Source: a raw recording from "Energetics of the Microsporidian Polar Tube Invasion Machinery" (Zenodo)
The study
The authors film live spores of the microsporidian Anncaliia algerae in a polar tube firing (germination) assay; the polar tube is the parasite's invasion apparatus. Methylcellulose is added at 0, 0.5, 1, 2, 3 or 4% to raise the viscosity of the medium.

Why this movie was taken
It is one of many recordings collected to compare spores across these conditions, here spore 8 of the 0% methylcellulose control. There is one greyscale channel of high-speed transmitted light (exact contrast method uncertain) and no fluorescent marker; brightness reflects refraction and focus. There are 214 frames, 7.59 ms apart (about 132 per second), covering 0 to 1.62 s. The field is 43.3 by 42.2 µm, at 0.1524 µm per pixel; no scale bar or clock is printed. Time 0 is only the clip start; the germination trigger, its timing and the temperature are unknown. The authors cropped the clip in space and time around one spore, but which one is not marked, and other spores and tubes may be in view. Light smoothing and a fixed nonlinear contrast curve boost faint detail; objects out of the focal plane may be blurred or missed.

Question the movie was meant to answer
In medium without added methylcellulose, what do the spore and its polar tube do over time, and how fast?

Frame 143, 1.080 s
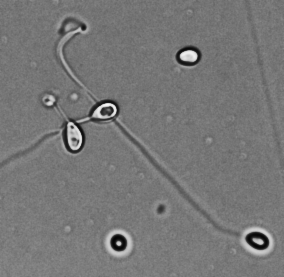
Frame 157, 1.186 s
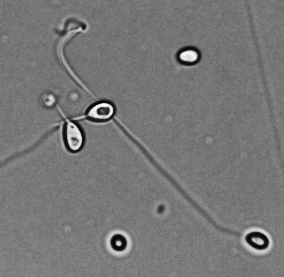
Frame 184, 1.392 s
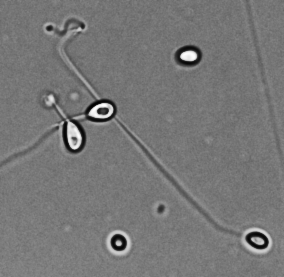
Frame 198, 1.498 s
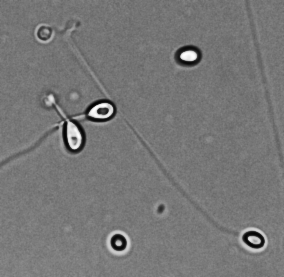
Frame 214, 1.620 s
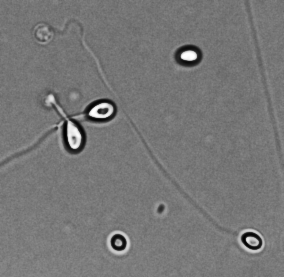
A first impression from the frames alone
Cargo released in under 0.1 s after about 1 s with the tip nearly still; the tube pales from spore to tip. Seen: the tip only creeps from about 0.4 to 1.377 s. A body then appears within one frame interval and swells to about 2.5 µm by 1.498 s. The shaft loses contrast first near the firing spore and then farther out, between about 1.40 and 1.46 s, while the unfired spore and knobbed tube keep their look. Inference: cargo waits behind a closed or incompletely everted tip and leaves when a gate opens, and the paling marks the tail of the cargo column. The abrupt start after slow creep suggests a gate rather than a steadily draining pressure. A pause before release is known in other microsporidia, but what sets its length is not explained here.

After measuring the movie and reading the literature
Parasite tube fades as its contents leave
In five of six films, a microsporidian spore fired its tube, waited, and then released its contents from the far end, and the tube faded only after the release began. In just two of the five did the fading clearly spread along the tube from the spore side towards the tip.

Two tests that the claim needs could not be run: nothing marks the cargo, and the spore's shape along the optical axis is hidden. A third went against it: over the whole measured shaft the main movie shows no significant spore-to-tip order of fading.

Microsporidia infect by turning a long tube inside out and passing the cell's contents through it. Here the corner spore extends its tube in about 0.3 s and then waits about a second. The wait is not quite still: the out-of-focus tip keeps lengthening by several micrometres and jumps about 0.5 µm just before release. Between frames 182 and 183 a round body appears at the end, reaching 2.1-2.3 µm in about 0.08 s.

The shaft then fades. This came after the body in 5 of 5 releases, across 0%, 0.5% and 4% methylcellulose, and not in the one tube that released nothing. Neighbouring spores, old tubes and debris kept their look, and undoing an assumed display curve made no difference. Focus or processing is therefore an unlikely cause. The clips are projections of a tube moving in depth, however, so straightening can contribute, and does at the distal bend.

The direction is weaker. In mid-shaft the fade moves outward in 2 of 5 releases: the main movie, about 650-710 µm/s, at one threshold only, and spore 3, about 735-1014 µm/s, in three of four tests. Spore 12 shows none, 0.5% shows none with one test reversed, and 4% is not significant. The trimmed rule was set after the whole-shaft rule failed.

The simplest reading is that a filled, distended tube empties and narrows. That is inferred; it agrees with cryo-ET of a related species. Whether a gate opens at the tip or the spore gives a second push is untested. Spore outlines show no clear prior shrinkage, but this is a weak test.

Most of this is published. The nearest paper opened, PMC7526891, reports the three phases, the 790±360 ms wait and the nuclear pause in this species. A review states the late-opening tip, and the source paper proposes buckling or bubbles. What remains is a label-free sign of emptying, not found in the passages read, with an outward order in some spores. Fast imaging of labelled cytoplasm would decide whether the fade is the tail of the cargo.

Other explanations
1. Second push from the spore (wall buckling or bubble, eLife): predicts spore shrinkage at or just before release. Main spore dark area 289 (frame 176), 286 (188), 270 (214); spore 3 outline steady at 2040-2054 px through frame 267, after release at 264. Weakly against prior collapse, but spore 3's segmentation failed at 268, 269, 272, and a dimple along the optical axis would be missed. About 40%.
2. Straightening and tension change height and contrast without emptying: explains the simultaneous second step, early distal loss and movies without a front; not the ordered mid-shaft fade in two movies. About 15% as sole cause, probably a contributor.
3. Narrowing from the opened tip backwards, or all at once: fits distal drops (main, spore 12), the 0.5% reverse order and spore 12's simultaneity. About 25% as the general pattern.
4. Focus drift, scaling or processing: neighbours stay level, and undoing an assumed asinh curve changes nothing. Under 3% for the fading. The apparent order is more vulnerable: baseline contrast rises along the main shaft (26 to 42).

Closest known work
Nearest: PMC7526891 (passages opened). Same species: elongation, a static phase of 790±360 ms, then cargo emergence; nuclei pause in all seven movies and reach 270±115 µm/s; wave amplitude falls as cargo emerges. Same pause, release and straightening.
PMC10381864 (passages opened): states the closed-tip/late-opening hypothesis (its ref. 48, Frixione 1992) and the driving-force alternative, and tube widening from 100 to 600 nm. This is the finding's gate idea.
PMC10942582 (passages opened): abrupt expulsion, buckling/bubble mechanisms.
PMC10931468 (passages opened): filled tubes over 120 nm, empty ones narrower, in Vairimorpha necatrix.
PMC10865828 (passages opened): sporoplasm droplet at the tip.
Frixione 1992 itself could not be opened.
Left as new: label-free fading after release (5 of 5), and its mid-shaft order in 2 of 5. Not found in the passages read; figures and full texts were not checked.

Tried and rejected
Rejected: main-movie half-fall timing and whole-shaft rule, neither showing order. My first front fits used thresholds and windows chosen after looking. The uniform trimmed rule was also designed after a check failed, so it is exploratory. Spore 12 speed depended on threshold (956, 1386, unresolved) and vanished under the uniform rule. In a check the spore 2 control gave 7 of 14 crossings at 0.85 on a poorly placed path; retraced, it gave none. The 0.5% outer path in a check missed the tube and was retraced; the inner 0.5% stretch (14 µm) gave no significant order. Body segmentation failed in checks, and for spore 12 at several frames.
Tests needed but not possible: labelled cargo; spore outline along the optical axis. Not attempted: quantified tip growth in other movies.

